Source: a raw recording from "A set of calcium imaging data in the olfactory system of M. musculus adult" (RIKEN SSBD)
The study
In vivo two-photon GCaMP imaging of the adult mouse olfactory system, from sensory neurons to mitral/tufted cells, comparing activity during nasal airflow (natural breathing, artificial sniffing or continuous flow) and during odors at several dilutions.

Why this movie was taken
One of many recordings, not chosen for what it shows and possibly uneventful. It films GCaMP3 in mitral/tufted cells (dendrites in glomeruli, inferred) of a living, tracheotomized mouse. Odor: 'Hex' (hexanoic acid or hexanal) 1:100, inferred from the file label, for 12 s. Artificial sniffing, one cycle per 0.6 s (inferred). Stimulus times were not recorded; onset near 55 s is inferred. Both panels show the same 453 x 24 µm strip. Top: fluorescence (gray). Bottom: dF/F against the 48-53 s mean, blurred 4 µm; black no change, red to yellow to white increase, blue to cyan decrease. The 272 frames, each the mean of 3 scans, are 0.103 s apart and cover 48.0-75.8 s of an 81 s recording. No motion or bleaching correction; detector offset not subtracted.

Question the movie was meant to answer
Does fluorescence in this strip change around the odor exposure or with the sniff cycle, and if so where, when and in which direction?

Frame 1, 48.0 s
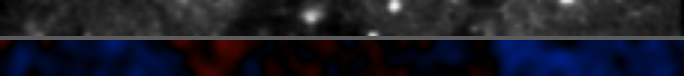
The strip crosses the olfactory bulb of a living mouse, probably at the glomerular layer, where sensory axons carrying the same odorant receptor converge and release glutamate onto the apical dendritic tufts of mitral and tufted cells. Calcium enters those dendrites when they are excited and brightens GCaMP3, so the signal reports the bulb's output neurons rather than the sensory axons. Periglomerular and other interneurons can also inhibit the tufts, so odor may lower calcium in some glomeruli while raising it in others. Because the mouse is tracheotomized, nasal airflow is set by the artificial sniff. In other work airflow alone can drive sensory neurons, some of which are mechanosensitive, so the experiment can compare airflow-locked activity with the response to hexanoic acid or hexanal.

The odor is not expected for about 7 s, so the tissue should be at rest apart from sniffing. Two broad stretches of diffuse, finely textured neuropil, probably dendritic tufts of separate glomeruli, sit slightly below their baseline mean, while a patch beside one of them is slightly above. The few compact bright spots, possibly cell bodies or thick dendrites, stand out in brightness but not in change. The regional dips could be one phase of a sniff-locked calcium rhythm, but a single frame cannot separate that from slow drift, movement or noise.

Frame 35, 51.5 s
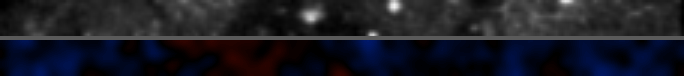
The output neurons already pulse with what is probably the artificial sniff. Calcium in the two neuropil stretches at opposite ends of the strip rises and falls together about every 0.6 s, by roughly 10% of resting fluorescence from trough to peak, with shared peaks near 48.3, 48.9, 50.0, 50.7 and 51.2 s. The darker middle tissue and the compact bright structures barely follow, and the change steps up at the neuropil borders, so this looks like glomerular activity rather than movement of the whole field. Before odor, airflow itself is the likely drive: nasal air movement is thought to lock sensory neurons to the sniff partly through mechanosensation [PMC7378796].

One event stands above the rhythm. The outermost 50 µm of one end brightens by about 17% between 49.3 and 49.6 s, stops at a fairly sharp boundary, and is back to the ordinary rhythm within half a second. The adjoining neuropil does not join in. A spontaneous burst confined to the output neurons of one glomerulus fits best, with no odor expected yet. No region shows a sustained change.

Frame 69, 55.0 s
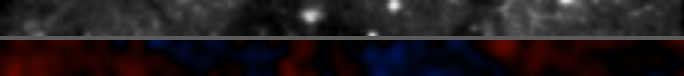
The output neurons keep pulsing with each presumed sniff, and nothing lasting has been added. Both ends of the strip dip together at 52.1-52.2 s, rise at 52.5 s and repeat this about every 0.6 s, each time changing by roughly 10%. Small timing differences between them, with the inner part of the far neuropil slightly ahead, leave single moments in which the two ends differ in sign. The middle tissue stays within a few percent of its mean.

The rise across the bordered tuft region near 54.3 s, about 10%, is one of these pulses: it equals the one near 48.3 s and is followed on time by another near 54.9 s. Its edge follows the border of the textured neuropil because the tufts of one glomerulus share their sensory input, which probably delivers glutamate on every airflow cycle. A regular rhythm held over more than ten cycles is unlikely to be noise or slow drift. The pulses do not grow in any lasting way, so there is still no odor response.

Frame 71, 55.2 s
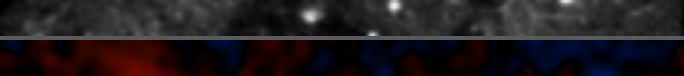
The output neurons are leaving the peak of an ordinary sniff pulse. Both neuropil stretches crested near 54.9 s, fall between 55.0 and 55.1 s, and the bordered tuft region is still low at 55.2 s, as expected from the 0.6 s rhythm. The indicator can follow such a fall: GCaMP3 releases calcium with a half-time near 0.13 s at 37 °C [PMC4630588], so part of each pulse can decay between sniffs.

The inner part of the far neuropil behaves differently. It rises to about 8% above baseline at 55.2 s, strongest in one patch, only about 0.3 s after its last peak, when the rhythm would keep it low. That size is no larger than an ordinary pulse, so one moment cannot show an odor response, but the early timing could mean that its sensory neurons are the first to meet the odor. An odor response should build and persist in the same glomerulus.

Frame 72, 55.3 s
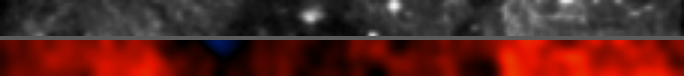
The output neurons in both neuropil regions now appear to be excited almost together, probably as the first odor-laden sniff reaches the sensory neurons. The sharply bordered tuft region goes from slightly below baseline to about 26% above it within a single 0.1 s step, and the opposite end, whose inner part was already mildly raised, climbs further to about 23%. The inner far neuropil therefore leads by about one step, perhaps because its sensory neurons reach threshold sooner. The darker tissue between them rises only weakly and keeps one small patch below baseline.

The bordered region's rise begins close to the edge of its neuropil, and its fine dendritic texture brightens too, as expected if convergent sensory axons release glutamate onto dendrites sharing a glomerulus. GCaMP3 can brighten this quickly when many dendrites fire together. The compact bright structures barely change, which makes a focus shift less likely.

The change is two to three times an ordinary sniff pulse, but a strong airflow-driven burst remains possible. Persistence, or repetition on successive sniffs, would support an odor response.

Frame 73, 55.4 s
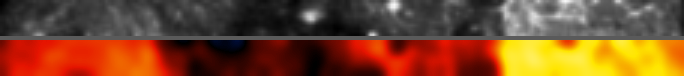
The output neurons of the bordered tuft region are now strongly excited, with calcium still climbing fast a tenth of a second after the rise began. Their dendritic mesh brightens visibly in the raw fluorescence and the increase fills the neuropil, stopping abruptly at its border. This fits one glomerulus whose sensory axons, probably sharing a receptor sensitive to this odor, release glutamate together onto the tufts. One already bright compact structure inside it gains proportionally less, so it may be a cell body or process less engaged than the surrounding dendrites.

The neuropil at the opposite end rises more modestly, perhaps because its receptor binds the odor less well or its interneurons restrain it more. Part of the tissue between them also rises weakly, but the stretch beside that far neuropil stays near baseline.

Continued growth and the sharp border make flicker or a focus shift unlikely. An odor response is now the better explanation, though only later sniffs can exclude an unusually strong airflow burst.

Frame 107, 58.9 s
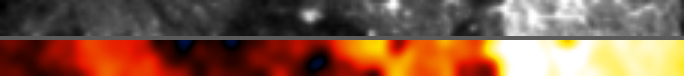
The output neurons of the bordered glomerulus are strongly excited throughout, and their response has already begun to wane. Calcium in their tufts climbs to roughly 175% above rest near 56.1 s, beyond the clipped dF/F scale, and the raw fluorescence then sinks to about 145% by 58.9 s. The decline includes the dendrites at the sharp border as well as the half farther away. Small pulses about 0.6 s apart ride on it. A brief airflow burst should have faded over these six sniffs, so this is very probably the odor response.

The tissue just across that border is recruited more slowly. It reaches about 50% by 56.1 s and its pulses keep growing, to nearly 60%, except around a compact bright structure that gains little. Its dendrites may belong to another responsive glomerulus, though out-of-focus light could contribute beside the border.

The inner far neuropil peaks at 57% near 56.0 s and then declines, while its outermost part pulses between about 10 and 28% at almost every sniff. The stronger early response therefore adapts while the weaker one mostly holds, perhaps through sensory adaptation or interneuron inhibition.

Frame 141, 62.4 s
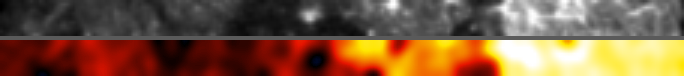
The output neurons now answer each presumed sniff with a large pulse, superimposed on a waning odor response. In the bordered glomerulus mean calcium slips from about 145 to 115% above rest, and the pulses grow to about 30 points from trough to peak. Its sensory axons probably still release glutamate on every sniff, with adaptation or inhibition reducing the sustained part. The neighbouring tissue pulses between about 45 and 70% without sagging, so bleaching is unlikely to explain the loss.

The glomeruli no longer peak together. Before odor the bordered glomerulus and the far outer neuropil crested at the same moment; now the bordered one lags the far outer neuropil and the neighbouring tissue by about 0.2 s, for example 62.3 against 62.05 s. Odor has therefore changed the timing of output within the sniff, as differences in receptor input or interneuron inhibition could do.

The inner far neuropil declines modestly, still reaching about 36% at each peak. The compact structure in the dark middle tissue has a below-baseline patch along one edge and a slight rise on the other. The structure has moved about 1 µm, so this is displacement rather than inhibition.

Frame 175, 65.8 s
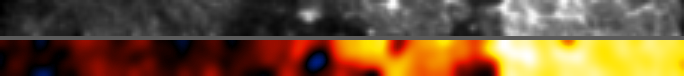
The output neurons of the bordered glomerulus stay excited more than ten seconds into the presumed odor, but more weakly and more rhythmically. Mean calcium falls to about 90% above rest, roughly half its peak, and each sniff adds a pulse of about 30 points. The dendrites near the sharp border have lost nearly the same fraction as those farther away, so the sag belongs to the whole glomerulus. Gradual receptor adaptation or reduced glutamate release could explain it. The neighbouring tissue keeps pulsing between about 45 and 68% around an unchanged mean, which makes bleaching less likely.

The far neuropil remains responsive on each sniff. Its inner part still swings between about 11 and 35%, a little lower each second, and its outer part between 10 and 31% until about 64.4 s, then less. A thin oblique process near the outer end, probably a dendrite, is raised at 65.2 s but not at 65.8 s, when the surrounding neuropil is also heading into a sniff trough.

The bordered glomerulus still peaks about 0.2 s after the far outer and neighbouring tissue. The below-baseline patch beside the compact structure persists, with that structure displaced by about 1 µm.

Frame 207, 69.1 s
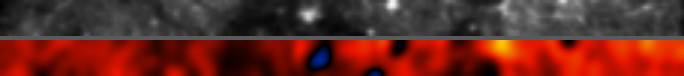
The output neurons lose their odor drive, glomerulus by glomerulus. The tissue just across the sharp border gives its last full pulse, about 65%, near 66.9 s and then declines almost without pulses to about 20%. The bordered glomerulus keeps pulsing to about 105% through 67.7 s, then its successive peaks fall to 77% near 68.2 s and 54% near 68.9 s. This collapse, about 12 s after onset, is much faster than the earlier sag and fits odor leaving the nose, followed by calcium clearance. The later fall may mean that its sensory neurons respond to lower concentrations, or that its tufts clear calcium more slowly.

The stretch beside the far neuropil, which stayed near 8% during odor and hardly pulsed, does the opposite: its fine texture brightens to about 27% near 68 s and then subsides. This looks like an off-response, perhaps release from interneuron inhibition; some neurons around glomeruli signal odor offset in other work [PMC3578271]. The far neuropil itself mainly keeps pulsing.

Dark patches beside compact structures emerge as the response fades; displacement may therefore explain what I earlier read as weaker engagement.

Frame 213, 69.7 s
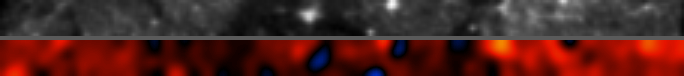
The output neurons of the bordered glomerulus keep pulsing on each presumed sniff after the odor response collapses. Their tufts dim to about 23% above rest near 69.2 s, brighten together to about 41% near 69.5 s, stopping at the sharp border, and ease by 69.7 s. This fits airflow or residual odor driving a brief pulse of glutamate from the sensory axons.

The far neuropil runs nearly opposite: its inner part falls to a minimum around 69.4 s, then partly recovers, and its outer part dims as the bordered glomerulus peaks. Before odor these regions rose together, so their timing within the sniff has diverged. In other work mitral and tufted cells lock to different sniff phases, partly through inhibition [PMC7378796], which may explain this.

The tissue just across the border mostly declines, from about 20 to 10%, with its former pulses nearly gone. Opposed changes with an abrupt step at the glomerular border argue against a uniform brightness artifact and make tilted tissue motion unlikely, though not excluded.

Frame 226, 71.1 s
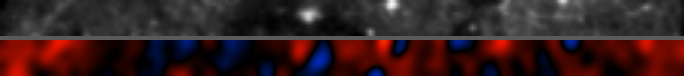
The output neurons of the bordered glomerulus pulse repeatedly while their remaining excitation drains away. Their tufts reach about 35% near 70.2 s and 32% near 70.7 s, and each trough is lower, about 12% at 70.5 s and 7% at 71.1 s. The spacing is one 0.6 s sniff, so each airflow cycle probably still draws glutamate from the sensory axons. At about 20 points from trough to peak the pulses are nearly twice as large as before odor, which suggests that clearing odor still adds to the airflow drive.

The far neuropil's outer part runs opposite, dimming at 70.2 s and recovering by 71.1 s, while its inner part reaches baseline by 70.0 s and pulses weakly about it. The two ends were synchronous before odor. Phase-shifted firing or interneuron inhibition could explain the change.

The tissue between changes little and the compact structures' dark patches hold, arguing against sideways movement. The falls within 0.2-0.3 s are compatible with GCaMP3, whose calcium release has a half-time near 0.13 s at 37 °C [PMC4630588].

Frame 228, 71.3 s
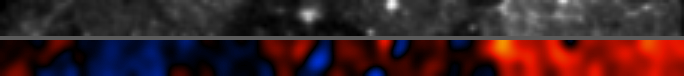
The output neurons of the bordered glomerulus are excited again, about one 0.6 s sniff after the pulse near 70.7 s. Their tufts climb from about 7% above pre-odor calcium at 71.1 s, a trough between sniffs, to about 25% across the neuropil by 71.3 s, and the dendritic mesh brightens with them. Each sniff probably still triggers a synchronized glutamate release from the sensory axons, through airflow itself or lingering odor.

The far neuropil again moves the opposite way: its outer part loses most of its elevation and its inner part sinks to about 7% below baseline. Phase-shifted firing or interneuron inhibition could produce this. A rhythmic focus tilt is a weaker explanation, because the tissue between and the compact structures stay nearly constant and the change begins abruptly at the glomerular border.

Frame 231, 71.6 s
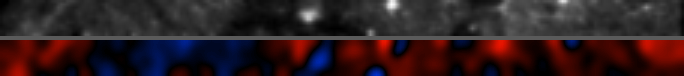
The output neurons of the bordered glomerulus are relaxing after their latest pulse, probably because the sensory axons release little glutamate between sniffs and the tufts clear their calcium. The decline is progressive, from about 20% above rest at 71.4 s to 14% at 71.5 s and 7% by 71.6 s. It nearly halves in each 0.1 s, close to the pace at which GCaMP3 itself can release calcium. This low point follows the one at 71.1 s by roughly one 0.6 s sniff. A patch exactly at the sharp border stays raised, but the tissue has moved by about 1.5 µm, so a bright edge sliding over darker tissue could account for part of it.

The far neuropil's outer part is lowest at 71.4 s and clearly raised by 71.6 s, again opposite to the glomerulus. Its inner part recovers only partly at 71.5 s, then dips again, so the two parts do not move as one. Phase-shifted firing or interneuron inhibition could explain this.

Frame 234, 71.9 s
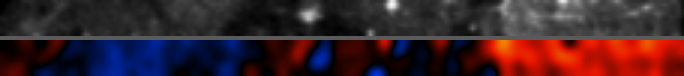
The sensory axons probably deliver another synchronized pulse of glutamate to the bordered glomerulus, and its output neurons are excited together. Their calcium bottoms out at 71.7 s, about 5% above rest, then rises modestly at 71.8 s and steeply to 27% by 71.9 s. The dendritic mesh brightens with it, and the increase largely stops at the sharp border. The pulse comes about 0.6 s after the previous one and is no smaller from trough to peak.

Airflow alone does not readily explain it. The pulse is about twice the pre-odor size and occurs while the far outer neuropil is falling, whereas before odor the two rose together. Residual odor, or a lasting change in interneuron inhibition, therefore probably still shapes the response to each sniff.

The far neuropil again runs opposite: its outer part loses most of its elevation by 71.9 s, while its inner part deepens to about 10% below baseline. Interneuron inhibition or phase-shifted firing fits; a focus tilt fits less well, since the compact structures and intervening tissue stay steady.

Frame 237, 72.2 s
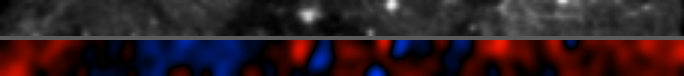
The output neurons of the bordered glomerulus relax again, completing another cycle of about 0.6 s. Calcium in their tufts holds near its peak through 72.0 s, drops to about 16% above rest by 72.1 s and 9% by 72.2 s, probably as the sensory axons fall silent between sniffs. The fall is within the reach of GCaMP3, so it need not be movement. A small patch at the sharp border stays raised as it did in the previous decline, at least partly because the bright edge has shifted.

The far neuropil repeats its own sequence too: the outer part bottoms near 72.0 s and is about 10% above rest by 72.2 s, while the inner part recovers from about 10% below baseline to just under it. Such repetition fits sniff-driven excitation with phase-shifted firing or inhibition elsewhere. The mouse's own breathing through the trachea could move the focus at a similar rate, but this should also change the compact structures and the tissue between, which hardly vary at this rhythm.

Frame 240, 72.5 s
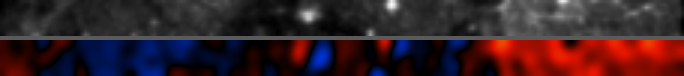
The sensory axons probably release another synchronized volley of glutamate onto the bordered glomerulus, re-exciting its output neurons. Calcium in their tufts reaches its trough at 72.3 s, about 0.6 s after the one at 71.7 s, then rises across the whole neuropil at 72.4 s and to about 22% above rest by 72.5 s. The dendritic mesh brightens with it, and the increase again largely stops at the sharp border. This peak is lower than the one near 71.9 s, as expected if residual odor is slowly leaving while airflow continues, though one smaller pulse proves little.

In the far neuropil, the outer part stays raised at 72.3 s and loses most of its elevation by 72.5 s as the glomerulus fills. The inner part, however, sinks further below baseline by 72.3 s, before the glomerulus rises, as it also did before the previous pulse. Inhibition triggered by this glomerulus therefore cannot easily explain that early dip; phase-shifted input or inhibition driven from elsewhere remain possible.

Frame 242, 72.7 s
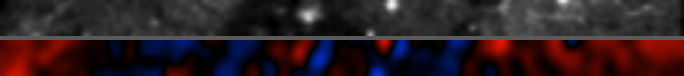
The output neurons of the bordered glomerulus begin relaxing from their latest pulse, probably because the sensory axons' glutamate volley has ended. Calcium in their tufts is highest at 72.5 s, about 0.6 s after the previous peak, eases at 72.6 s and falls to about 9% above rest by 72.7 s. The patch at the sharp border again keeps its elevation; because the tissue is displaced there, I would not take it as evidence that those dendrites clear calcium more slowly.

In the far neuropil, the outer part stays weakly raised until 72.6 s, then brightens broadly by 72.7 s while the inner part recovers almost to baseline. The two parts therefore share this upswing, as they did near 72.1 s, and could both be released from inhibition or receive later input. The patches beside the compact structures barely change, arguing against sideways movement within the cycle. A focus tilt would also produce opposite changes at the two ends, but it should grow smoothly across the strip, whereas the pulse appears abruptly at the glomerular border.

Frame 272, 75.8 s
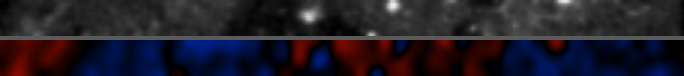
The output neurons of the bordered glomerulus answer each sniff to the end, with pulses that shrink toward their pre-odor size. Calcium in their tufts peaks near 73.1, 73.7, 74.3, 74.9 and 75.5 s, without a missed cycle, and the peaks fall from about 18 to 7% above rest. The troughs also fall, from a few percent above rest to 5% below, and 75.8 s is one such trough. The average over a sniff is thus back near rest rather than clearly suppressed. Odor probably clears gradually from the nose and airflow continues as a drive, though recovery from adaptation or inhibition could contribute.

The far outer neuropil keeps alternating with it, with one stronger pulse of about 20% near 72.9 s confined to the outermost part. The far inner neuropil stays a few percent below baseline throughout, pulsing weakly, which suggests lingering inhibition or reduced airflow drive after its odor response, though drift could contribute. The tissue across the border is weakly raised but shows almost no rhythm.

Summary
In the olfactory bulb, sensory axons carrying the same receptor excite mitral and tufted dendrites within a glomerulus, and GCaMP3 reports the resulting calcium. Before odor, neuropil at both ends of the strip already pulsed together about every 0.6 s, by roughly 10%, probably driven by airflow at the artificial sniff rate. One end also gave a brief local burst near 49.5 s. Between 55.2 and 55.4 s, one sharply bordered neuropil, probably a glomerulus, was strongly excited, and the far neuropil more modestly.

The bordered glomerulus peaked near 175% above rest at about 56.1 s and sagged throughout to about half of that while the odor lasted. Tissue just across its border held 50-60% without sagging. The far inner neuropil declined from 57% peaks to below 30%, but it and the far outer part still pulsed on every sniff. As odor ended, the neighbouring tissue lost its drive after 66.9 s and the bordered glomerulus after 67.7 s, while a stretch beside the far neuropil brightened transiently near 68 s. The bordered glomerulus then kept pulsing, with its pulses shrinking toward pre-odor size by 75.8 s.

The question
For odor exposure, the answer is clear: calcium rises abruptly at 55.3-55.4 s, most strongly in the bordered glomerulus, and collapses after about 67-68 s, matching a 12 s odor. Three other trials show the same pattern. No clear odor-evoked decrease appears during odor; the below-baseline patches beside compact structures reflect displacement of about 1 µm. Afterwards, the far inner neuropil settles a few percent below baseline.

For the sniff cycle, fluorescence changes at 0.60 s throughout, before, during and after odor. The glomeruli peak together before odor. During odor the bordered glomerulus lags the far outer neuropil by about 0.2 s, and afterwards by nearly half a cycle. No sniff signal was recorded, so the link rests on the expected period. Tissue motion is unlikely: the rhythm steps up at glomerular borders, the compact structures hardly show it, and its phase changes with odor.

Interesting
First, odor shifts the bordered glomerulus later within the sniff, and the shift outlasts the main response in all four trials. Residual odor, altered inhibition, or different mitral and tufted contributions could explain it; in other work these cell types lock to different sniff phases [PMC7378796]. I am confident of the shift, not of its cause. Record airflow, image glutamate and calcium together, and block GABA receptors locally.

Second, the stretch beside the far neuropil barely responds during odor but rises to about 27% near 68 s. It also rises at odor end in the three other trials. Release from inhibition is a plausible cause, since neurons around glomeruli can signal odor offset [PMC3578271]. Confidence in the event is high and in the mechanism low. Vary odor duration and image local interneurons.

Third, the bordered glomerulus loses about half its calcium during odor while adjacent tissue does not. Receptor adaptation or reduced glutamate release in one input channel could explain this better than bleaching. Confidence is moderate. Image sensory-axon calcium in both glomeruli during the same exposure.

